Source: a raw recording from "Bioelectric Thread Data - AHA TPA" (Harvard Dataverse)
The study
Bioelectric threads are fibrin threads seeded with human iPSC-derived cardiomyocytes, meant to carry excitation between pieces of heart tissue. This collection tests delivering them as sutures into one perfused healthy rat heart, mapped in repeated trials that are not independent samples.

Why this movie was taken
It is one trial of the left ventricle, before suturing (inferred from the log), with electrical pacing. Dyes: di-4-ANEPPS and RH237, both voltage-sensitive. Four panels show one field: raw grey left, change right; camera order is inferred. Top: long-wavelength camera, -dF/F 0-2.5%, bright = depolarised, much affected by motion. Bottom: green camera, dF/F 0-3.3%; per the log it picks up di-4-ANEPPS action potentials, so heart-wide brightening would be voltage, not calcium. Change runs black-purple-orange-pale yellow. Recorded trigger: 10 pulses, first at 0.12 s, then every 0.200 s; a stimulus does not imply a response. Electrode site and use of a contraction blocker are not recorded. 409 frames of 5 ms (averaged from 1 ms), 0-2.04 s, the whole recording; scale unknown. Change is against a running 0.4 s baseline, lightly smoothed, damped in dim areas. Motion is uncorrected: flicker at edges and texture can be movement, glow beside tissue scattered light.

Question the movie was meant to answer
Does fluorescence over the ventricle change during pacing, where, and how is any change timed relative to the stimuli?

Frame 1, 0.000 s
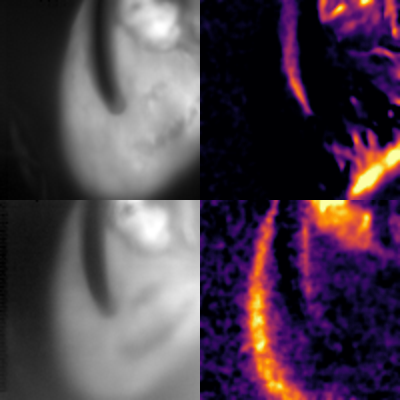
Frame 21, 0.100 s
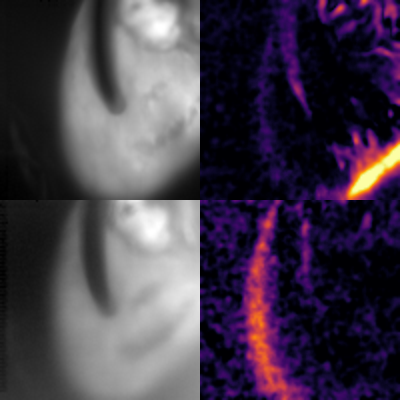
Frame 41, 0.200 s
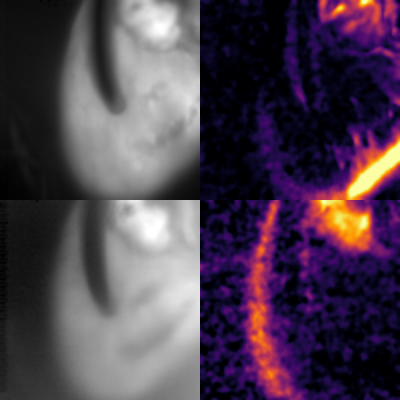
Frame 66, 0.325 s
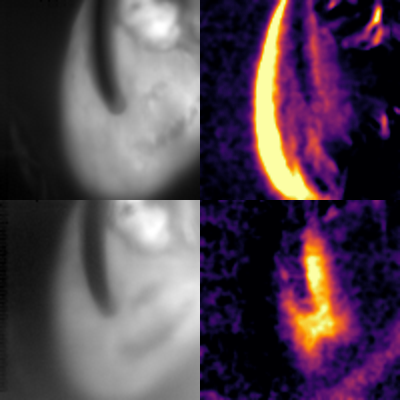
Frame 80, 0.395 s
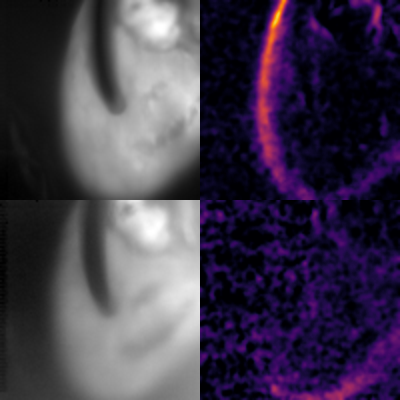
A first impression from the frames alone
Lobe activation is missing after every fourth pulse, and the delay seems to lengthen by less than a frame before each miss. Frames: the lobe stays silent after pulses 2, 6 and 10 and fires after every other pulse. The notes give a nearly fixed 75-80 ms delay, but lobe frames at the same phase differ. At 75 ms after the pulse the lobe is fully lit after pulse 3 (0.595 s) and only partly lit after pulse 5 (0.995 s), just before the miss at pulse 6. It is strong after pulse 8 (1.595 s) and smaller and weaker after pulse 9 (1.795 s), just before the miss at pulse 10; at 85 ms (1.805 s) it is still clearly lit, while the matching frame after pulse 3 was almost dark. Before the miss at pulse 2 the whole lobe lit only at 80 ms. Established: growing delay before a dropped beat is the signature of Wenckebach block in the AV node. Inference: this is 4:3 retrograde Wenckebach with steps of a few milliseconds, hidden by 5 ms averaging. It would be a repeatable readout of nodal function in a trial meant only to map the ventricle.

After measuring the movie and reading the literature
Paced rat heart: backward conduction drops every fourth beat
In one recording of a rat heart paced from the ventricle five times a second, the signal travelling backwards to what looks like an atrial lobe came one to two thousandths of a second later on each successive beat and then failed at three of ten pulses, each four apart, although one beat after a failure was probably started by the heart's own pacemaker.

One rat heart, one paced movie. The ventricle answers all ten pulses; a basal lobe, probably atrial, answers seven and is silent after pulses 2, 6 and 10, while scattered ventricular light is still visible there. Its events come 200-205 ms apart in runs, as the pacing does, not at the 260-325 ms spontaneous cycle of the unpaced movies. Excitation therefore most likely reaches the lobe backwards from the ventricle.

What could not be tested comes first. There is no nodal or His signal, no second paced trial, no 1 ms data, and no sinus beat of this lobe in the same view. The site of block is inference.

The reader suspected a delay growing by less than a frame before each miss. That is so at 3 of 3 measurable steps. Raw frames show it without a model: in the 75-80 ms frame the lobe is full after pulse 3, less lit after 4, weak after 5; brighter after 8 than after 9. Relative to the ventricle the fitted delays are 77.3 ms, miss, 73.6, 74.9, 76.7, miss, 53.6, 74.2, 76.3, miss. Two templates, centroids and both cameras agree on the order, and the steps hold with six ventricular references. The 5 ms averaging did not create them: simulated constant delays scatter by 0.10-0.15 ms, and none of 120 runs gave such steps.

Three things limit the Wenckebach reading. Only one miss has clean beats on both sides, with a fall of 3.2-3.7 ms. The steps do not shrink within the one full group. An unpaced movie shows a slow 1.8 ms drift without any block.

The beat after pulse 7 departs from the pattern. It is 20 ms early although recovery matched that before pulse 3 (328 and 326 ms), and the order across the lobe differs from the six others, more than sampling would give. A cruder per-pixel map did not single it out. The likeliest cause is the sinus node firing, or meeting the returning wave, after the miss; a faster retrograde route is possible. So only pulses 3-5 form a complete group.

The record does not mention this. Block with increments too small for ordinary recordings is described, the retrograde form is a standard clinical measure, and Wenckebach conduction has been optically mapped in rabbit. What is left is a tidy incidental case in a rat heart; use as a nodal readout is untested.

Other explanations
1. All-or-none (Mobitz II-like) block with unrelated slow delay drift (0.12): for, tiny steps that do not shrink beat by beat, one clean reset, and a 1.8 ms drift in unpaced movie 004; against, 1-2 ms per beat is faster than that drift, and delay falls 3.2-3.7 ms across the one clean miss. 
2. Block below the node with micro-increments (0.3 as the site): such increments are described there; untested here. 
3. Independent sinus rhythm (0.03 for the whole pattern): against, lobe spacing follows pacing; it may explain P7 alone. 
4. P7 over a faster retrograde route (0.25): fits early time and different order; against, P3 after the same rest did not use it. 
5. Averaging, frame phase or template error (0.02): tested by simulation and not supported; two cameras agree. Motion is not corrected, but the top camera, where motion is worst, gives the same order. 
6. Pulse-time jitter: real, about 0.9 ms on P1-P3, measured and removed; steps survive with all six ventricular references.

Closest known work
Nearest opened: PMC11390567 (passages): review stating that apparent all-or-none block can be Wenckebach with increments too small for standard recordings; human, anterograde. Left as new: only the case itself, a retrograde one in a rat heart, seen optically. 
PMC10154624 (passages): optical mapping of Wenckebach conduction in rabbit AV node; same method; atrial pacing, anterograde, delays 20-89 ms. 
PMC10036810 (passages): rabbit AV node model with retrograde conduction curves; its Wenckebach example is anterograde. 
PMC4070392 (passages): optical A-V delay and 2:1 block in rabbit; anterograde. 
PMC1586161 (passages): lists a ventriculoatrial Wenckebach point among its abbreviations, so the retrograde form is a standard clinical measure. 
PMC13544948 (passages): human AVNRT, cites 4:3 VA ratios. 
Ten searches found no rat retrograde Wenckebach paper, but they cover PMC titles and abstracts only.

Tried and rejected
Per-pixel centroid maps of the lobe went partly against the P7 reading: P3 and P5 deviated as much as P7 (rms 0.80, 0.95 and 0.81 ms). They depend on frame phase, so block template fits were preferred; there P3 still shows a small residual gradient in x, and with the smooth template the chi2/dof of P4 and P8 (3.4, 3.5) also exceeds 1, against 8.9 for P7. My earlier recovery figures (122-124 against 123-127 ms) were counted from the pulse and are replaced by ventricle-based ones. Dimness before misses as lower amplitude was rejected: fitted amplitudes are nearly equal.

